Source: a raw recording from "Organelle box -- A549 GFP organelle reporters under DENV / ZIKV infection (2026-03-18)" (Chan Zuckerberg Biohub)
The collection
Live A549 human lung adenocarcinoma cells, each well carrying one GFP-tagged organelle marker, were imaged in 3D every 6 hours on a spinning-disk confocal, with Dengue virus, with Zika virus or uninfected (two replicate wells). For this marker there are 9 Dengue, 9 Zika and 18 uninfected fields.

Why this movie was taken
It is one uninfected control field, from well A6, for comparison with the infected wells. Left: GFP-tagged RAB11A, a marker for recycling endosomes, as the archive's maximum projection, which may not span the cells' whole depth; gamma 0.7, fixed contrast, and the brightest parts can saturate. Right: label-free phase reconstructed from brightfield, one plane. No nuclear, membrane or infection channel is shown. There are only 4 frames, at 0, 6, 12 and 18 h after the first; the archive says only that filming began a few hours after virus was added to the infected wells. Scale 0.353 µm per pixel. Cells can move, divide or detach unseen between frames. Bleaching, drift and focus are uncorrected, and fields of one well may overlap and are not independent replicates.

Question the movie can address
Without virus, how do the RAB11A signal, the cells' shapes and their coverage of the field compare across 18 h?

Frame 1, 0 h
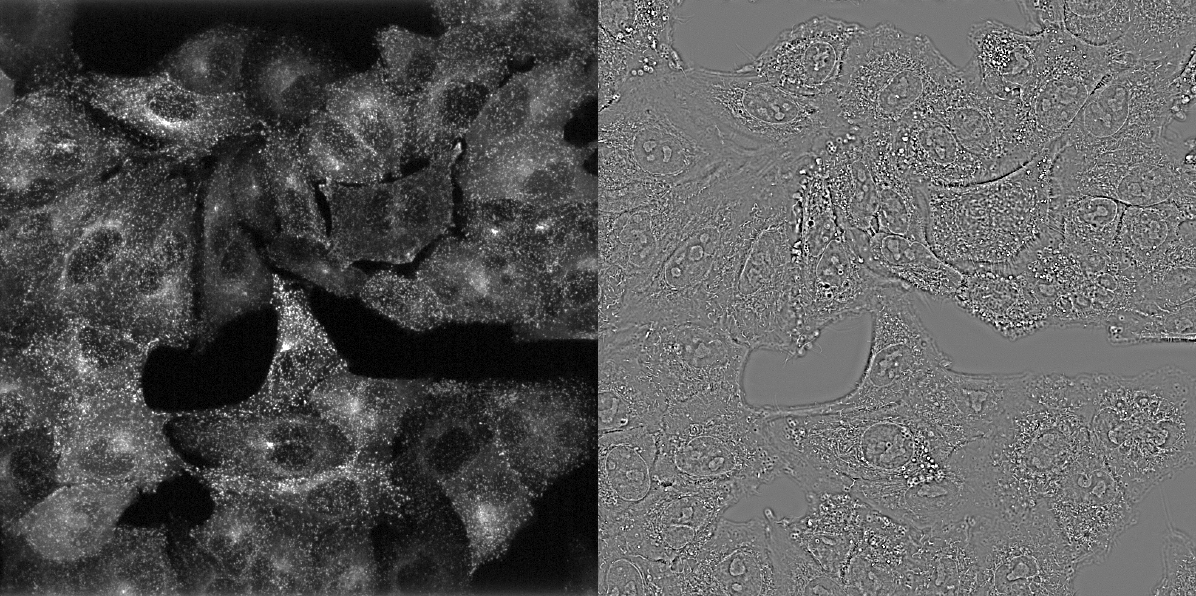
These A549 cells are flattened lung epithelial cells, each running a recycling pathway marked by GFP-RAB11A. From other work, RAB11A in its GTP-bound form sits on recycling endosomes and recruits effectors, including Rab11-FIPs that link to myosin V. Cargo such as transferrin receptor and integrins passes through a compartment near the centrosome and returns to the plasma membrane in vesicles moved along microtubules and actin. With no virus here, the field will show how far this pathway and the cell layer change over 18 h of ordinary culture.

At the start the cells form an incomplete sheet, with smooth, often concave free edges around bare gaps, probably held taut by cortical actin. Most cells are well spread, and phase shows intact nuclei with nucleoli. RAB11A marks many small puncta reaching the cell margins, and several cells also have a compact bright focus beside the nucleus, consistent with the pericentriolar recycling compartment. The hazier signal between puncta may be cytosolic RAB11A or unresolved vesicles. Cells differ strongly: the tapered cell bridging two gaps is packed with bright puncta while neighbours are dim, probably from unequal expression, though cell thickness could contribute. So this uninfected population is already heterogeneous, and a single snapshot cannot show vesicle traffic.

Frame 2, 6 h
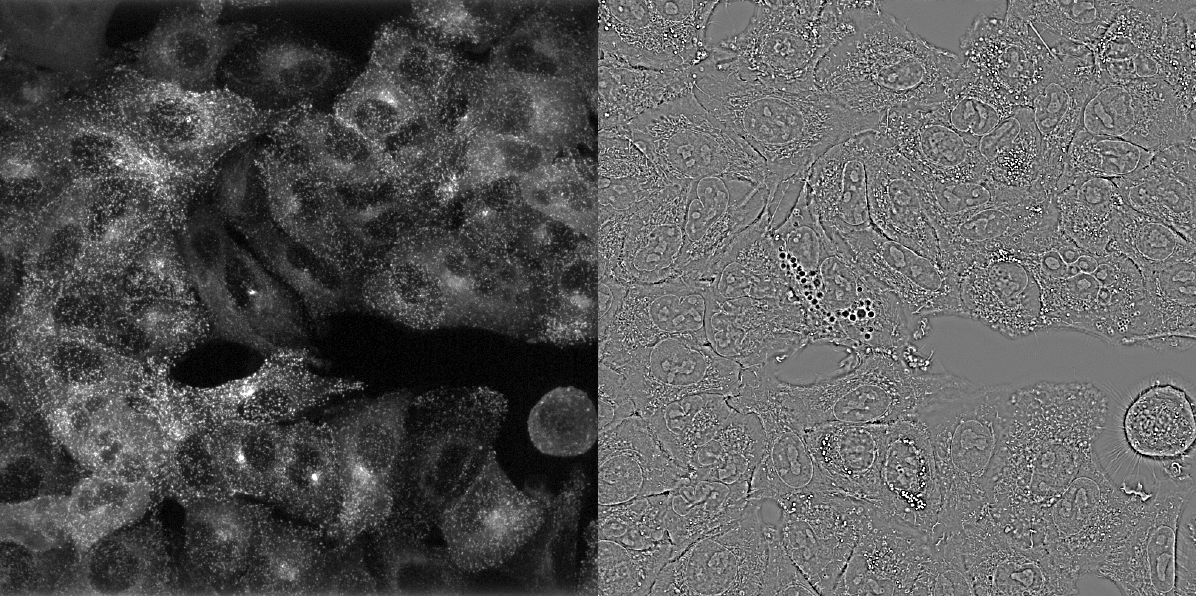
The sheet is closing most of its gaps, probably by cells spreading and crawling into free space; bare substrate has fallen from about 9% to 5% of the field. The gap enclosed at mid-field has shrunk to a small ellipse, the slits around the polygonal cell have sealed, and the lower-left hole is almost gone. The bright tapered cell no longer spans two gaps; a similar punctate cell lies flat below the ellipse. Just below it, two neighbouring nuclei with similar refractile granules, each with a bright RAB11A focus, may belong to daughters of the single cell there before, though no division was caught.

Coverage is not rising everywhere: on the right, a sphere about 25 µm across, tethered by retraction fibres, stands where a spread cell lay, leaving bare substrate around it. Its RAB11A looks mostly diffuse with a dimmer centre, but stacked signal in a thick cell would blur puncta. Mitotic rounding is likely; detachment remains possible.

Elsewhere puncta and juxtanuclear foci persist, so recycling endosomes keep their general organisation as cells rearrange. Dark droplets, few at the start, are now conspicuous among the dim central cells. They are perhaps lipid or vacuoles, and they lack matching RAB11A.

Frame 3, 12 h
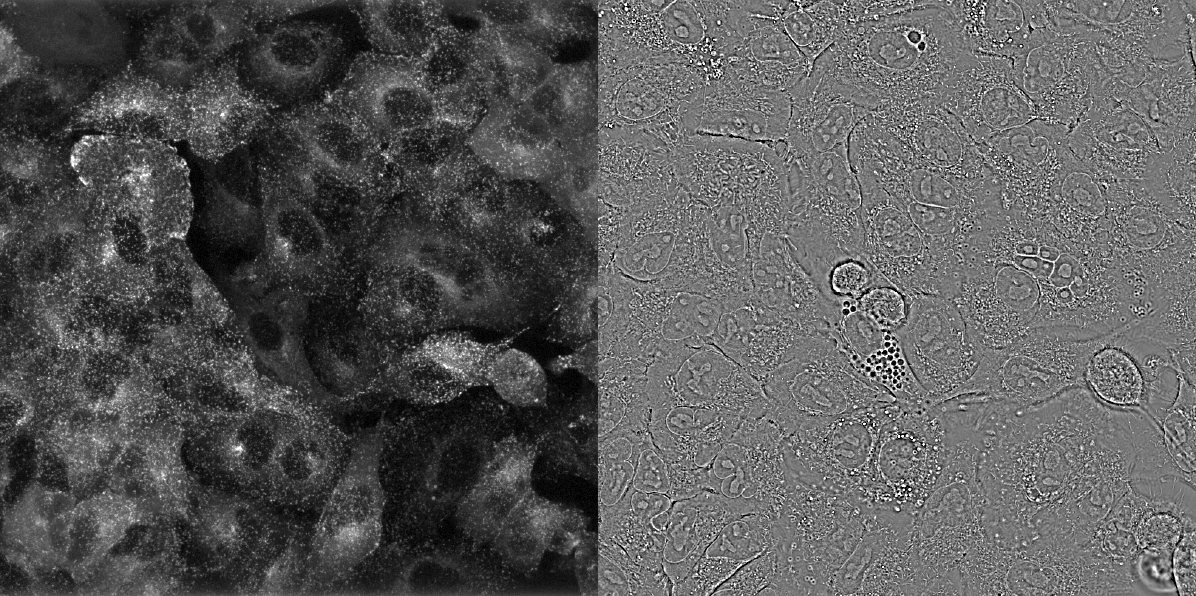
The sheet has almost closed: cells have spread or crawled across the mid-field ellipse and most of the large gap to its right, leaving less than about 1% of the field bare. Some RAB11A-dark areas, such as the wedge beside the bright cell at upper left, show cells in phase, so darkness there reflects low expression more than bare substrate.

The tethered sphere is gone from its earlier position. Nearby, a smaller rounded cell, about 20 µm across and trailing a thin process, adjoins a flat cell dense with RAB11A puncta. They could be its daughters respreading unequally, or the sphere could have shifted and the bright tapered cell migrated in; mitosis remains unproven. More rounded cells have appeared at the lower right corner.

The granular pair stays together without a clear border between its nuclei, so a binucleate cell is as plausible as the daughters I suggested. One RAB11A focus persists and the other is looser, perhaps a dispersed recycling compartment or a focal change.

Two small spheres, about 10 and 13 µm wide and dim for RAB11A, now sit pressed together above the droplet-filled cell. Their close pairing suits recent daughters, but they could be dying. Elsewhere, puncta and juxtanuclear clusters persist despite rearrangement.

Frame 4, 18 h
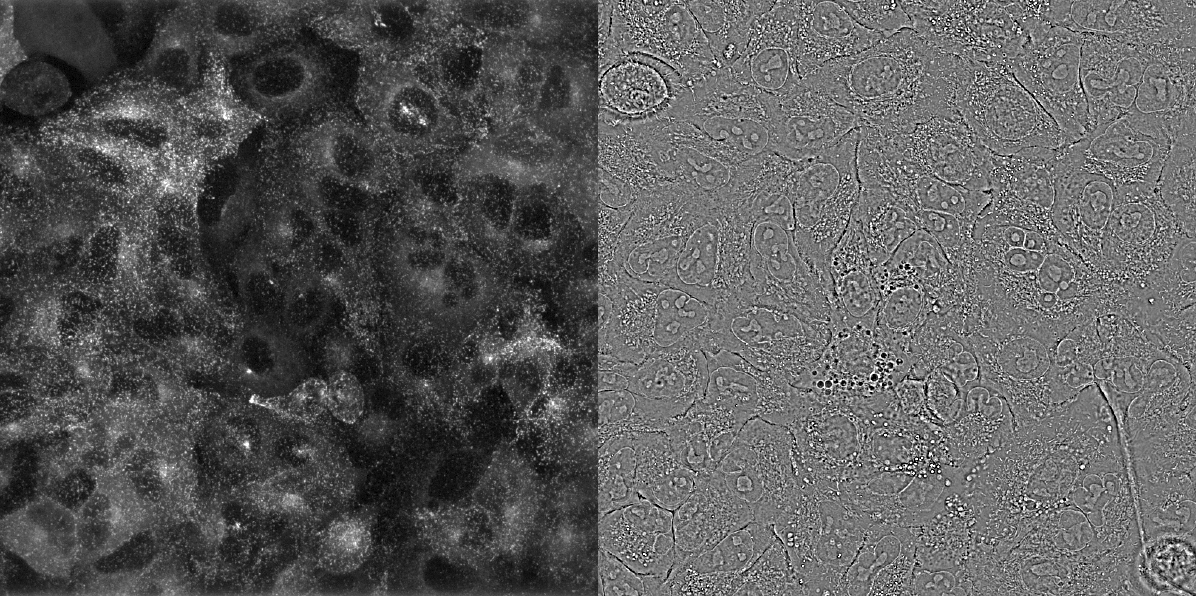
The sheet is now essentially confluent: no bare gap is detectable in phase, and the patches still dark for RAB11A mostly contain weakly expressing cells. Crawling and spreading probably closed the last gaps, perhaps with some division.

The two small spheres are gone, and flat cells with intact nuclei occupy that site, with droplets scattered among them. Respreading after division therefore looks likelier than the death I allowed, though the cells cannot be traced.

Flat, punctate cells with several nuclei now occupy the place of the rounded neighbour, so it has probably respread or been replaced. From that cluster a straight process about 55 µm long reaches a rounded cell at the lower right corner; a retraction tail or an intercellular bridge would fit. A compact two-lobed punctate pair lies to one side, by migration or division.

A new large sphere at upper left, where a flat cell lay before, has dim RAB11A with a darker core, consistent with mitotic rounding. At upper right, a flat cell carries two bright RAB11A clusters about 7 µm apart over its dark nuclear area, where nucleoli are no longer distinct. It is probably in prophase, with recycling endosomes gathered at separating centrosomes; in other human cells Rab11 endosomes associate with centrosomes late in division (PMC8933627).

Elsewhere puncta and juxtanuclear foci persist. Without virus, recycling endosomes keep their general organisation over 18 h, while individual cells' shape, position and brightness vary considerably, a background any infection effect must exceed.

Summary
A549 cells spread and rearranged into a nearly complete sheet while RAB11A kept its pattern of scattered puncta and juxtanuclear foci. From other work, RAB11A vesicles return receptors and integrins to the plasma membrane (PMC6356010), which could support spreading; the movie does not test that link. At 0 h the flat cells surrounded several bare gaps, with RAB11A puncta out to their margins and bright juxtanuclear foci in some. By 6 h the gaps had narrowed, while a tethered sphere with mostly diffuse RAB11A stood on the right, probably in mitosis. By 12 h cells covered nearly all the substrate. That sphere was gone from its place, and a smaller rounded cell adjoined a punctate one nearby. Two small spheres had appeared beside the droplet-filled cell. By 18 h flat cells occupied both sites, the sheet was essentially confluent, a new sphere stood at upper left, and a flat cell with paired RAB11A clusters was probably entering mitosis. Division, migration and death cannot be separated reliably at six-hour spacing.

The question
Partly answered. Coverage is the clearest result: bare substrate falls from about 9% of the field at 0 h to 5% at 6 h, under 1% at 12 h and none detectable at 18 h. Two other uninfected fields, one from each well, began emptier and also filled in, from roughly 28% to 3% and 38% to 9% bare. Most cells stay flat, while free-edged cells give way to cells packed against neighbours, and a few rounded cells appear from 6 h onward. RAB11A remains in scattered puncta and juxtanuclear foci in all four frames, with strong differences between cells. Mean RAB11A brightness over the signal-bearing area is about 8% lower at 18 h than at 0 h, and 8 to 11% lower in the other two fields. Bleaching, thickness, focus and newly counted dim areas could each produce so small a change. The right half is dimmer than the left in every frame, most clearly at 6 and 12 h, so it shows no special loss at 18 h. These few control fields cannot set the normal range or show any virus effect.

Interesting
First, at 18 h a flat cell at upper right carries two RAB11A clusters about 7 µm apart over a nuclear area without distinct nucleoli. Recycling endosomes may be gathered at separating centrosomes in prophase; a recycling compartment split above an interphase nucleus is the alternative. Confidence is moderate; DNA and centrosome labels with minute-scale imaging would decide.

Second, RAB11A brightens at some cell tips and edges: the polygonal cell's corner at 0 h, an upper-left margin at 12 h and a narrow tip at 18 h. Recycling vesicles may gather at protruding or retracting edges. However, the polygonal and upper-left cells show no clear nucleus in the phase plane and may be raised, so thicker or folded margins are a serious alternative. Confidence is low; a membrane marker and an integrin-recycling assay would test it.

Third, dark droplets near mid-field are few at 0 h and prominent from 6 to 18 h, without matching RAB11A. They could hold lipid or vacuoles outside this recycling compartment. I am confident of the droplets, not their identity; neutral-lipid and lysosomal dyes would distinguish these.

Fourth, a right-hand cell holds a cluster of round, clear compartments in all four frames. From 6 h most clearly contain a nucleolus-like body, and the larger ones exclude RAB11A as nuclei do. A fragmented nucleus or micronuclei from an earlier faulty division is therefore likelier than vacuoles. Confidence is moderate; DNA and lamin labelling would decide.

